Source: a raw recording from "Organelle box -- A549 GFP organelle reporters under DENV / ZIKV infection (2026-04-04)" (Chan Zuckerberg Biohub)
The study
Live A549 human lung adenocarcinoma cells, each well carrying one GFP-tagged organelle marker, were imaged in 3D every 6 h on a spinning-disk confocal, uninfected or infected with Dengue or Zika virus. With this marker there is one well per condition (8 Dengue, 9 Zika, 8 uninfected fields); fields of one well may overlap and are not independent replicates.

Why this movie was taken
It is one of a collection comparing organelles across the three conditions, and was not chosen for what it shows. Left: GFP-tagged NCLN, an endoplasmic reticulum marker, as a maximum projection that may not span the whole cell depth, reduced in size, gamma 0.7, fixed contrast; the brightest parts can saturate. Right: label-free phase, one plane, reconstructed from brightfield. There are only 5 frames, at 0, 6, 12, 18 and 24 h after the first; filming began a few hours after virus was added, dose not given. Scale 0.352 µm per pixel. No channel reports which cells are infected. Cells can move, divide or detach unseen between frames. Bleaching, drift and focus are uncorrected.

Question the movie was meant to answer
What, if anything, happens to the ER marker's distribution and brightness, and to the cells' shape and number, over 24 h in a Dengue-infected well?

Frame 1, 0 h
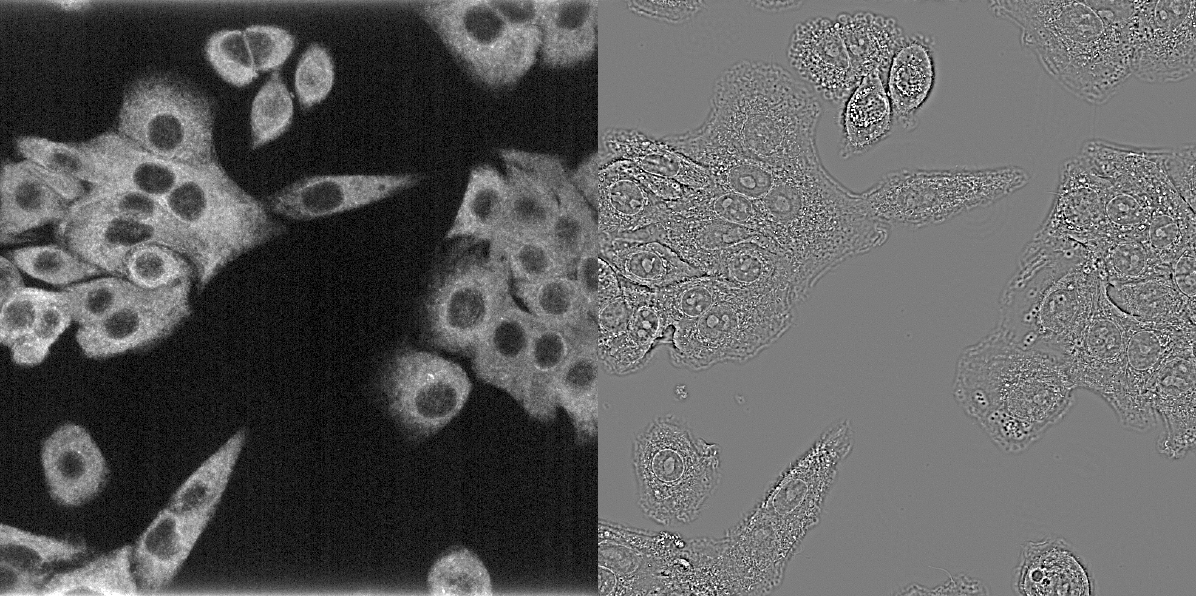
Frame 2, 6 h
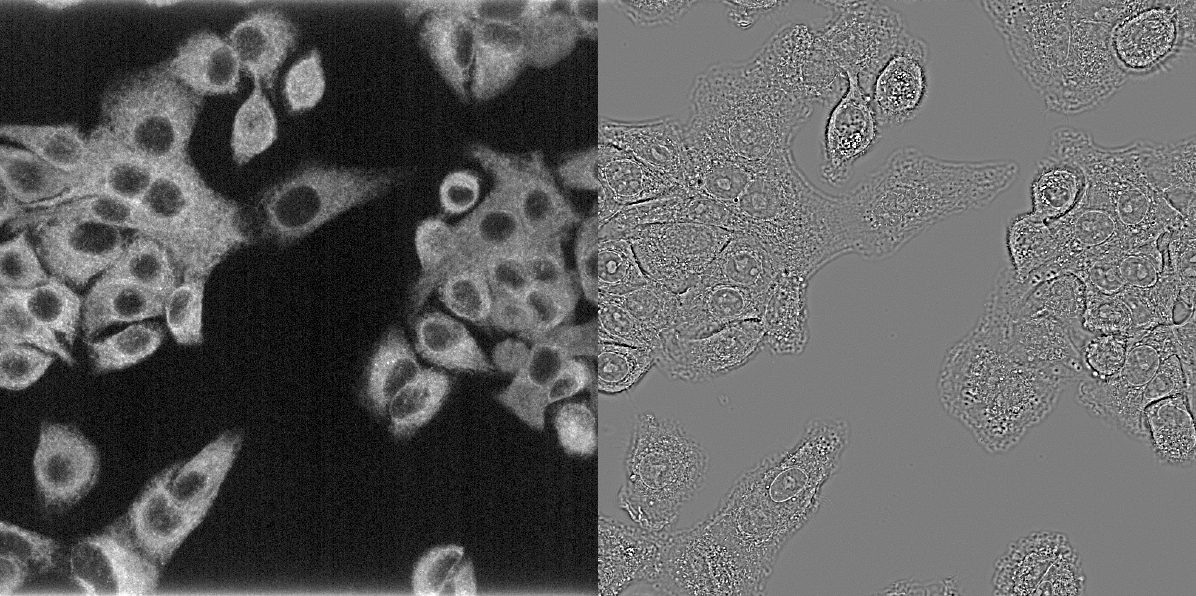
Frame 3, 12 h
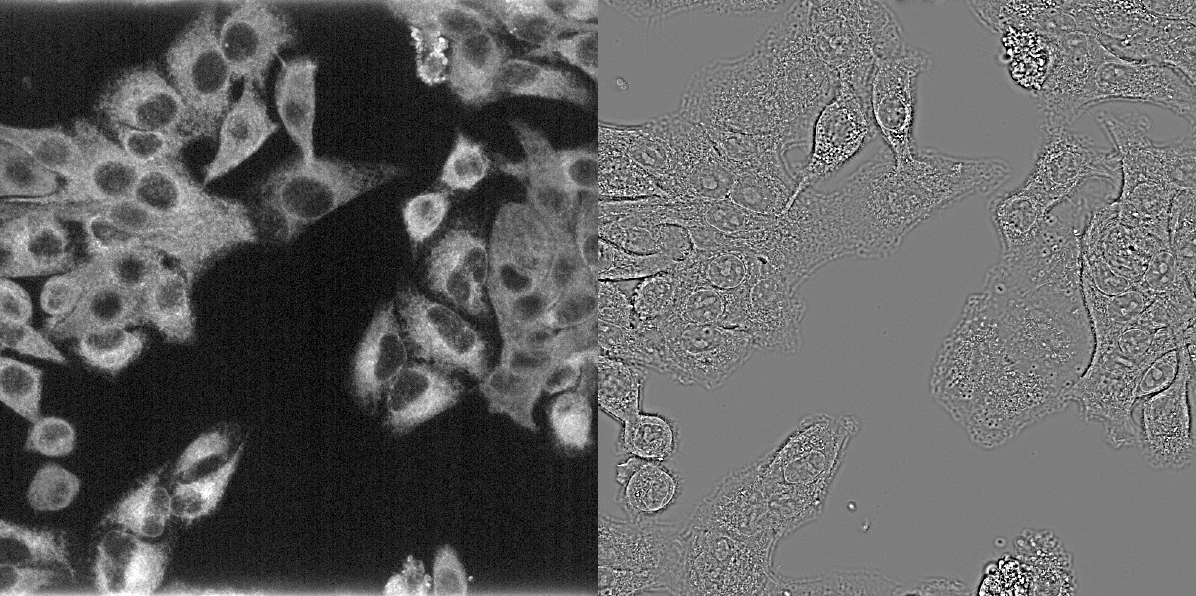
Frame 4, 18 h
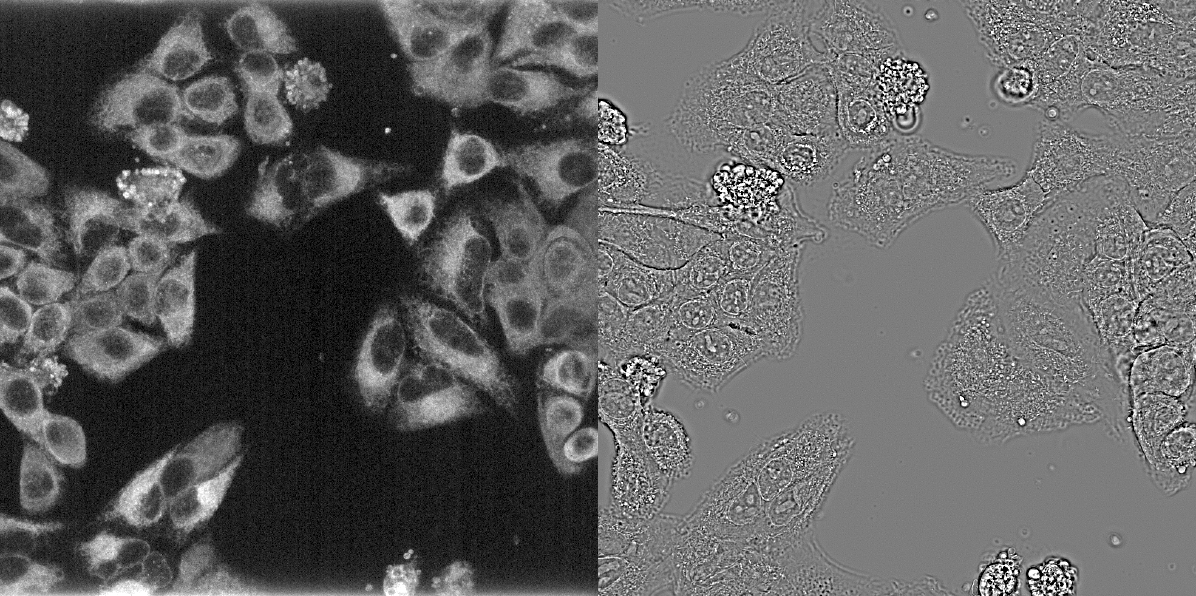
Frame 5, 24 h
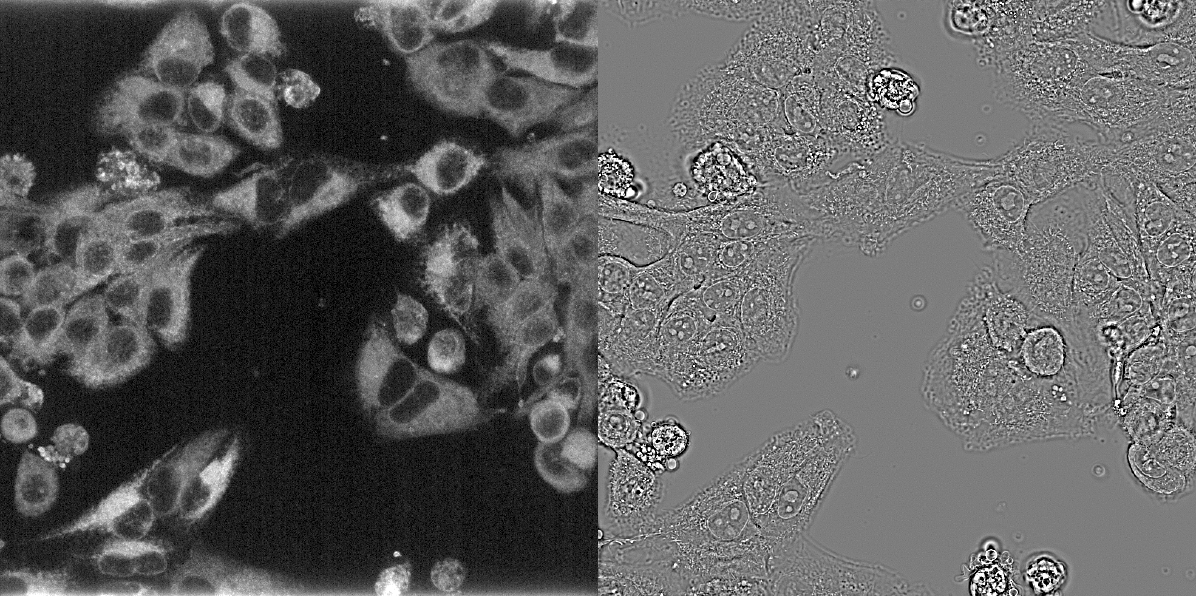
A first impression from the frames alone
NCLN segregates into sharp-edged blocks that last across neighbouring cells. One cell has NCLN massed on one side of its nucleus at 6 h. At 12, 18 and 24 h adjacent cells keep dense, fairly uniform blocks with abrupt edges, while the rest of their cytoplasm is dim. Phase still shows a flat, attached group with nuclei and nucleoli, so this is not general rounding or dying. In other work flaviviruses concentrate ER beside the nucleus, so a local focus of infection is possible (inference). Polarity, shared ancestry, uneven thickness or transgene stress (organised smooth ER) are alternatives. The persistence and the grouping in neighbours make it notable.

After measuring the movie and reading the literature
ER piles up beside nuclei in infected wells
In this Dengue-treated well, and more strongly in one Zika-treated field, a minority of flat cells came to hold an endoplasmic reticulum protein in a dense patch on one side of the nucleus within 24 hours, which resembles what flavivirus infection is already known to do, although no cell here is shown to be infected.

Which cells are infected, how thick they are, and whether a second ER protein behaves alike cannot be tested here. What follows is a real redistribution with an inferred cause.

The endoplasmic reticulum (ER) protein NCLN is even through the lower spindle group at 0 h. At 12, 18 and 24 h three interior patches per frame hold it densely on one side of nuclei, measuring 37-127 µm² and two to four times brighter than their surroundings. That ratio includes nuclei and neighbours; against hand-set points in the same cells it is 1.8 to 5.2, depending on how near the thin margin one measures. Saturation is negligible, and the cells stay flat with nucleoli.

The abrupt edges are mostly where ER simply ends: at the nucleus and the neighbouring cell. Along the same cell the signal usually fades gradually. One neighbour loses its patch after 12 h, and cells can be matched only between 18 and 24 h. The 6 h example touches the bright border.

Is it linked to virus? In shuffled crops, scored after I had seen the movies, strict blocks at 24 h were 3/20 and 3/20 in two Dengue fields, 10/20 in one Zika field and 2/60 in three uninfected fields; at 0 h, 0/48. The excess leans on Zika; Dengue alone is 6/40. An automated count of very bright compact patches agrees at 24 h (5, 2, 5 against 1, 0, 0), but weakens at a lower threshold and disappears at the lowest. One uninfected field had four such patches at 6 h and many softer one-sided cells. An angular asymmetry score did not separate conditions. There is one well per condition.

The best explanation, about 0.65, is the known gathering of ER beside the nucleus by flaviviruses. The nearest paper, PMC10754076, describes dense perinuclear compartments of 50-300 µm² rising from 16 h, in Zika and by its text Dengue. PMC13288479 shows one-sided clustering with calnexin-marked ER in A549 cells with West Nile or Zika virus. PMC7708840 and PMC9640912 are consistent. Shared infection among neighbours is inference.

Polarity or uneven thickness is the main rival, about 0.22. A maximum projection could make a tall region brighter, and it cannot resolve depth; it would less easily explain the rise over time and the rarity in uninfected crops. Display and cropping do not produce it.

There is no source paper. Only the marker is new, and whether this translocon subunit is selectively enriched is unknown.

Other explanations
1. Polarity, crowding or uneven thickness in a narrow group (about 0.22 as the main cause). For: sharp edges lie at the nucleus and cell border; uninfected_7 has many bright one-sided cells and 4 compact patches at 6 h; sector score fraction >1.5 at 24 h: main 0.31, DENV_7 0.26, ZIKV_2 0.62, uninfected 0.31, 0.21, 0.35. Against: strict blocks in 2/60 uninfected crops at 24 h, and uninfected_7 compact patches fall to 0 by 24 h while infected fields rise. It very likely sets block shape.
2. Organised smooth ER from the GFP fusion (about 0.05). For: ER fusions can do this (abstracts). Against: the same marker is in uninfected cells, 2/60.
3. Stress or interferon response in treated wells without replication in that cell, or a plain well-to-well difference (about 0.07). Cannot be tested with one well each; dying cells are more evident in the treated wells.
4. Display, saturation, focus or border artefact (about 0.01 for interior blocks). Saturation under 0.1%; neighbours in the same frame are diffuse. The border cell is excluded.

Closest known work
Nearest: PMC10754076 (opened in passages). Live ER marker in Zika infection (HeLa named for a time-lapse); ER gathers into bright dense perinuclear main replication compartments of 50-300 µm², rising from 16 hpi; text says Dengue does the same (their Fig. S2B-E, not seen). Same appearance, size and rough timescale; differs in marker and resolution, and it has the viral staining we lack.
PMC13288479 (opened in passages): A549 with West Nile or Zika virus; replication vesicles and calnexin ER cluster on one side of the nucleus, calnexin symmetric in mock. Same cell type and one-sidedness; immunofluorescence; passages read show no Dengue test.
PMC7708840 (opened in passages): Zika in U87 cells; dense ER crescent overlapping dsRNA, with GFP ER reporters. Same shape; no Dengue result in passages read.
PMC9640912 (opened in passages): live U2OS with Dengue; perinuclear ER signal rises over 20 h, not in mock. Same virus; no block shape in passages read.
PMC11915877 (abstract only): JEV NS1 concentrates perinuclear ER.
PMC7505659 (abstract only): Nicalin in the ribosome-bound multipass translocon; no infection.
Left as new: only the NCLN marker in live Dengue-treated A549 cells.

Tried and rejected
Field-wide p95/median rises in main 1.52 to 1.72 and DENV_7 1.52 to 1.73, but uninfected fields span 1.52-1.83: does not discriminate. Angular-sector score: confounded by cell edges and gaps; only ZIKV_2 stands out. Compact-patch count: separates at 2.1x the frame median at 24 h, weakly at 1.8x, not at 1.5x; the 2.1x cut was one of three tried and is not a pre-set test. Sharp edge as a special ER boundary: mostly rejected. Phase as a thickness measure: not usable, one texture-like plane.

